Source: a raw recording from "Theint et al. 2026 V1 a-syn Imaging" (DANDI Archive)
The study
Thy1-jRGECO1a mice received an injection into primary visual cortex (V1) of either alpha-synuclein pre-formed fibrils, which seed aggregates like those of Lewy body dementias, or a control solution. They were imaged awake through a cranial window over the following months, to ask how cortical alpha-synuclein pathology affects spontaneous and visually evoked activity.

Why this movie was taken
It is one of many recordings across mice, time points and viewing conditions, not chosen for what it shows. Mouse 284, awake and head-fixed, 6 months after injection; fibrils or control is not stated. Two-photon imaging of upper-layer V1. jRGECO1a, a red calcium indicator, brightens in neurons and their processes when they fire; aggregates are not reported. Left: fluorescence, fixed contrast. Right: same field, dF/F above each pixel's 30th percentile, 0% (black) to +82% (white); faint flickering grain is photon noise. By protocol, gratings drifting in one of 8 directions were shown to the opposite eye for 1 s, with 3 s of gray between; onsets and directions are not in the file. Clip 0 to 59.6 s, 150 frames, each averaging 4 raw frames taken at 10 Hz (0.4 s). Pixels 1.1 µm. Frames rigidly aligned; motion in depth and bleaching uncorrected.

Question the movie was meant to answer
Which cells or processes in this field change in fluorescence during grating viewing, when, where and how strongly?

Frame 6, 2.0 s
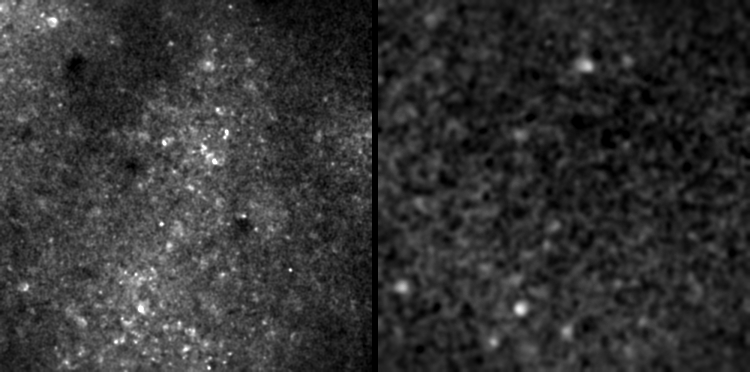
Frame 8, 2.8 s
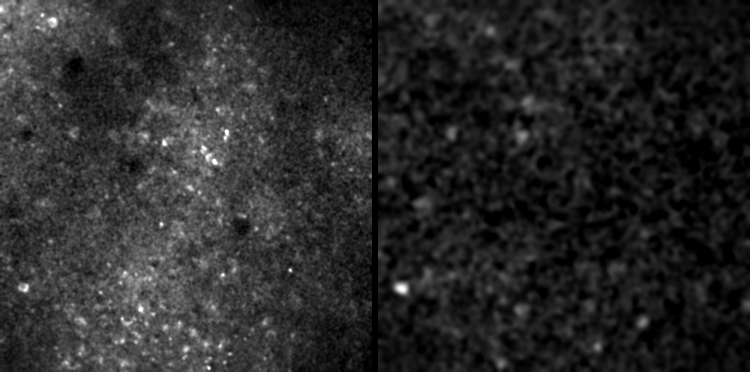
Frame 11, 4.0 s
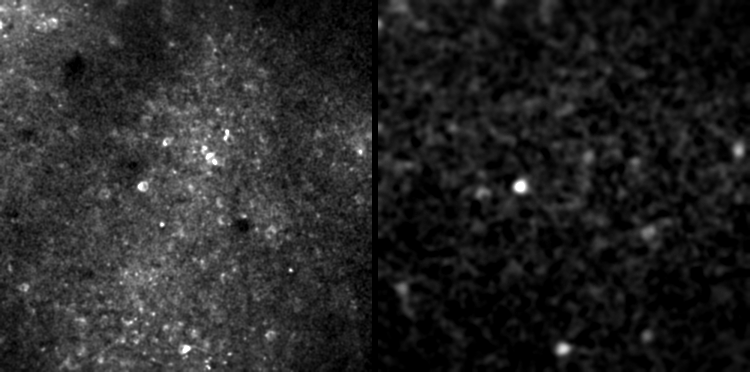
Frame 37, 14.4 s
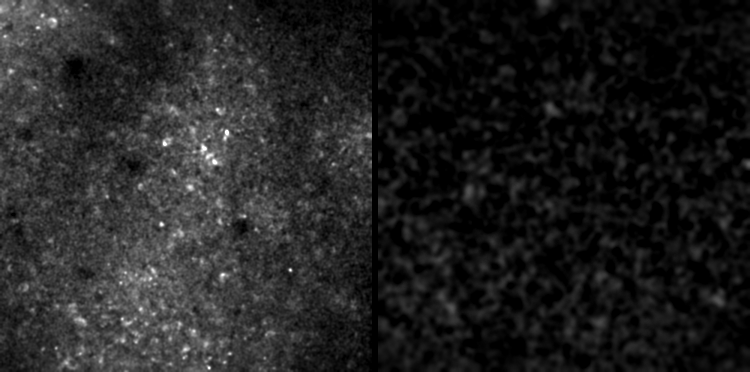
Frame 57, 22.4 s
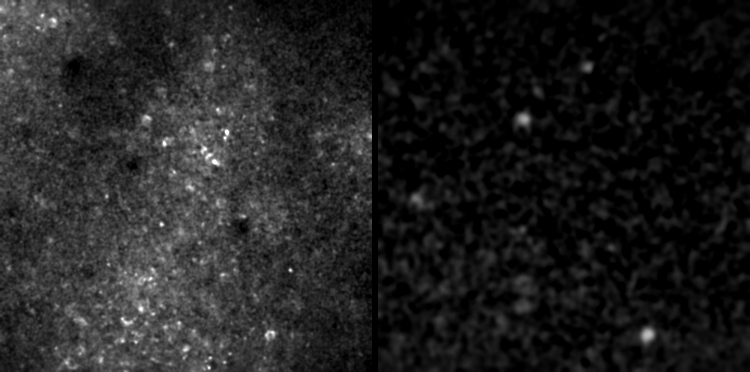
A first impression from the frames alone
Activity patterns appear to return after about 32 s, which is eight grating periods. Seen: at 10.0 and 42.4 s the same four positions are raised together: the upper cell, two cells on the side away from the cluster, and one low cell. At 6.8 and 38.8 s the same two low cells are active, more weakly the second time. At 2.0 and 34.0 s one low cell recurs. By the notes, the upper cell rises at 2.0, 6.4, 10.0 and 18.0 s, then at 34.4, 38.0 and 50.0 s, and a weak rise is visible at 42.4 s. The cluster lights one side at 10.8-11.6 s and the other at 12.0-12.4 s; the same order returns weakly at 42.4-43.2 and 44.0 s. Known: the protocol uses 8 directions, so a fixed-order cycle would last 32 s. Inference: the file may hold nearly two passes of one direction sequence, which would allow rough tuning to be recovered without a stimulus log. Against it: the central cell of 3.6-5.6 s and the edge cell of 2.8-3.2 s do not repeat, the upper cell's 22.4 s rise has no listed partner, and the strong cluster burst at 35.2 s falls at 24 s, not 32 s. The sheets are also a selected sample of frames.

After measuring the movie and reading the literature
Hint of a 32-second repeat in visual cortex
A few nerve cells in this mouse's visual cortex lit up together again about 32 seconds later, which here is barely more than chance, although one of four other stripe-viewing recordings (the same mouse, five months earlier) shows such a repeat clearly.

Neurons in mouse primary visual cortex prefer particular directions of a drifting grating. If eight directions are shown in one fixed order, one every 4 s, the same cells should light up together every 32 s. The first reader thought this movie shows that.

It does so at best weakly: after correction for nine candidate lags, 32 s is not significant here (p=0.14-0.35). The movie is locked to the stimulus: traces from 155 active spots correlate at multiples of 4 s, as in 5 of 5 grating movies and not in the one black-screen movie. Counting events, 32 s is the highest lag, with uncorrected p of 0.017-0.038, but 20 s is about as high. Graded traces give p=0.15, trial matching does no better than background points, and removing five spots abolishes the effect.

Of the reader's pairs, 10.0/42 s share 5 spots of 15 and 6.8/38.8 s share 6 of 26; the first is equalled at 20 s. The pairs at 2.0 and 18.0 s share only two each. The order of the two cluster halves does return, in two spots, though one had already risen early in the first pass and both fire together at 35.2 s. Several named cells fire often, so coincidences are expected.

The clear case is another recording. In the same mouse at 1 month, 32 s stands alone, with corrected p of 0.0005-0.002, 6 of 6 trial pairs above the mean, and no peak at rate-matched background points. It survives loss of its ten strongest spots. The other three mice do not pass. Mouse 432 is telling: the strongest 4-s locking, yet 12 and 20 s exceed 32 s.

So 1 of 5 grating movies passes. Direction-tuned responses to a repeated order are the likely account there (about 80%); for this movie that account and chance are close (50% and 40%). What is seen is recurrence; that direction drives it, and that the order is fixed, are untested without a stimulus log or the full recording. Frame averaging does not single out every eighth trial, but the short excerpt leaves only six or seven pairs at this lag.

None of this is new biology. In-order grating sequences with stable responses are in print (PMC8397766), as are this indicator line's tuned responses to eight directions (PMC6181368). The source paper could not be opened; its Methods may settle the order. Injection group is unknown, so nothing here bears on alpha-synuclein.

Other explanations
1. Chance coincidences among often-firing cells, picked from sampled frames: about 40% for this movie. For: corrected p=0.14-0.35, graded p=0.15, effect lost without 5 spots, two of the named pairs share only 2 spots. Against: 32 s was predicted beforehand and is the top event lag. It does not explain the 1-month movie.
2. Randomised or block-randomised order with a lucky arrangement in the clip: about 15% for the 1-month movie. For: 3 of 3 other mice show no significant peak. Against: 6 of 6 trial pairs above the mean there. Only a log settles it.
3. Intrinsic slow rhythm or recurring behaviour: about 5%. Against: narrow peak on a multiple of 4 s, absent in the black-screen movie; but that is one movie, from another session, with no behaviour recorded.
4. Processing artefact: about 3%. Averaging 4 frames puts exactly 10 averaged frames in a 4-s trial, which does not single out the eighth. Largest shift 1 raw px; frame mean removed; no duplicate frames; background points lack the 32-s peak in both mouse 284 movies. Motion in depth remains uncorrected. The excerpt does limit power: 60 s gives at most 6-7 pairs at 32 s.

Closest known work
Nearest: PMC8397766 (opened at keyword passages): awake mouse V1, two-photon imaging, 12 grating directions presented in order, the sequence repeated 8 times, with stable responses. Same: a fixed-order cycle, so tuned responses return each cycle. Differs: GCaMP6s, known log, 12 directions, 6-s period.
PMC6181368 (opened at passages): Thy1-jRGECO1a lines give tuned responses to 8 directions. Differs: anaesthetised, labelled trials.
PMC4040453 (opened at passages): decodes 8 directions from V1 population vectors with known labels. Differs: light anaesthesia, OGB dye.
PMC8643497 (opened): alpha-synuclein seeding with in vivo cortical imaging; in the passages returned, nothing on gratings.
Left as new: nothing biological; at most a hint about stimulus order in one unlabelled archive file.

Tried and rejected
Rolling 20-s detrending with subtraction of the phase mean: made artificial dips at multiples of 4 s and raised the 12-s lag even in the black-screen movie (p=0.0036); its p values are not used.
Trial-matching ranks: fail here (0.555, background 0.557), succeed at 1 month (0.963, background 0.612), so the method finds a real case. In mice 323 and 408 the 32-s rank is 0.551 and 0.474; mouse 432 reaches 0.733 (background 0.466), the highest of its lags, which favours the claim.
Graded lag excess: 32 s ranks first of the 16-44 s lags in 4 of 4 other grating movies, which favours the claim, but block shuffles give p=0.34 and 0.45 in mice 323 and 408 and 0.02 in mouse 432, uncorrected.
Aligning 8-position matrices across movies: best correlations 0.20-0.64 from 8 shifts, no null run, not used.
Dropping the strongest spots lowers z in any movie by construction; only survival is informative.
My first draft understated the cluster order (a check adds the second spot) and gave uncorrected p values too much weight.

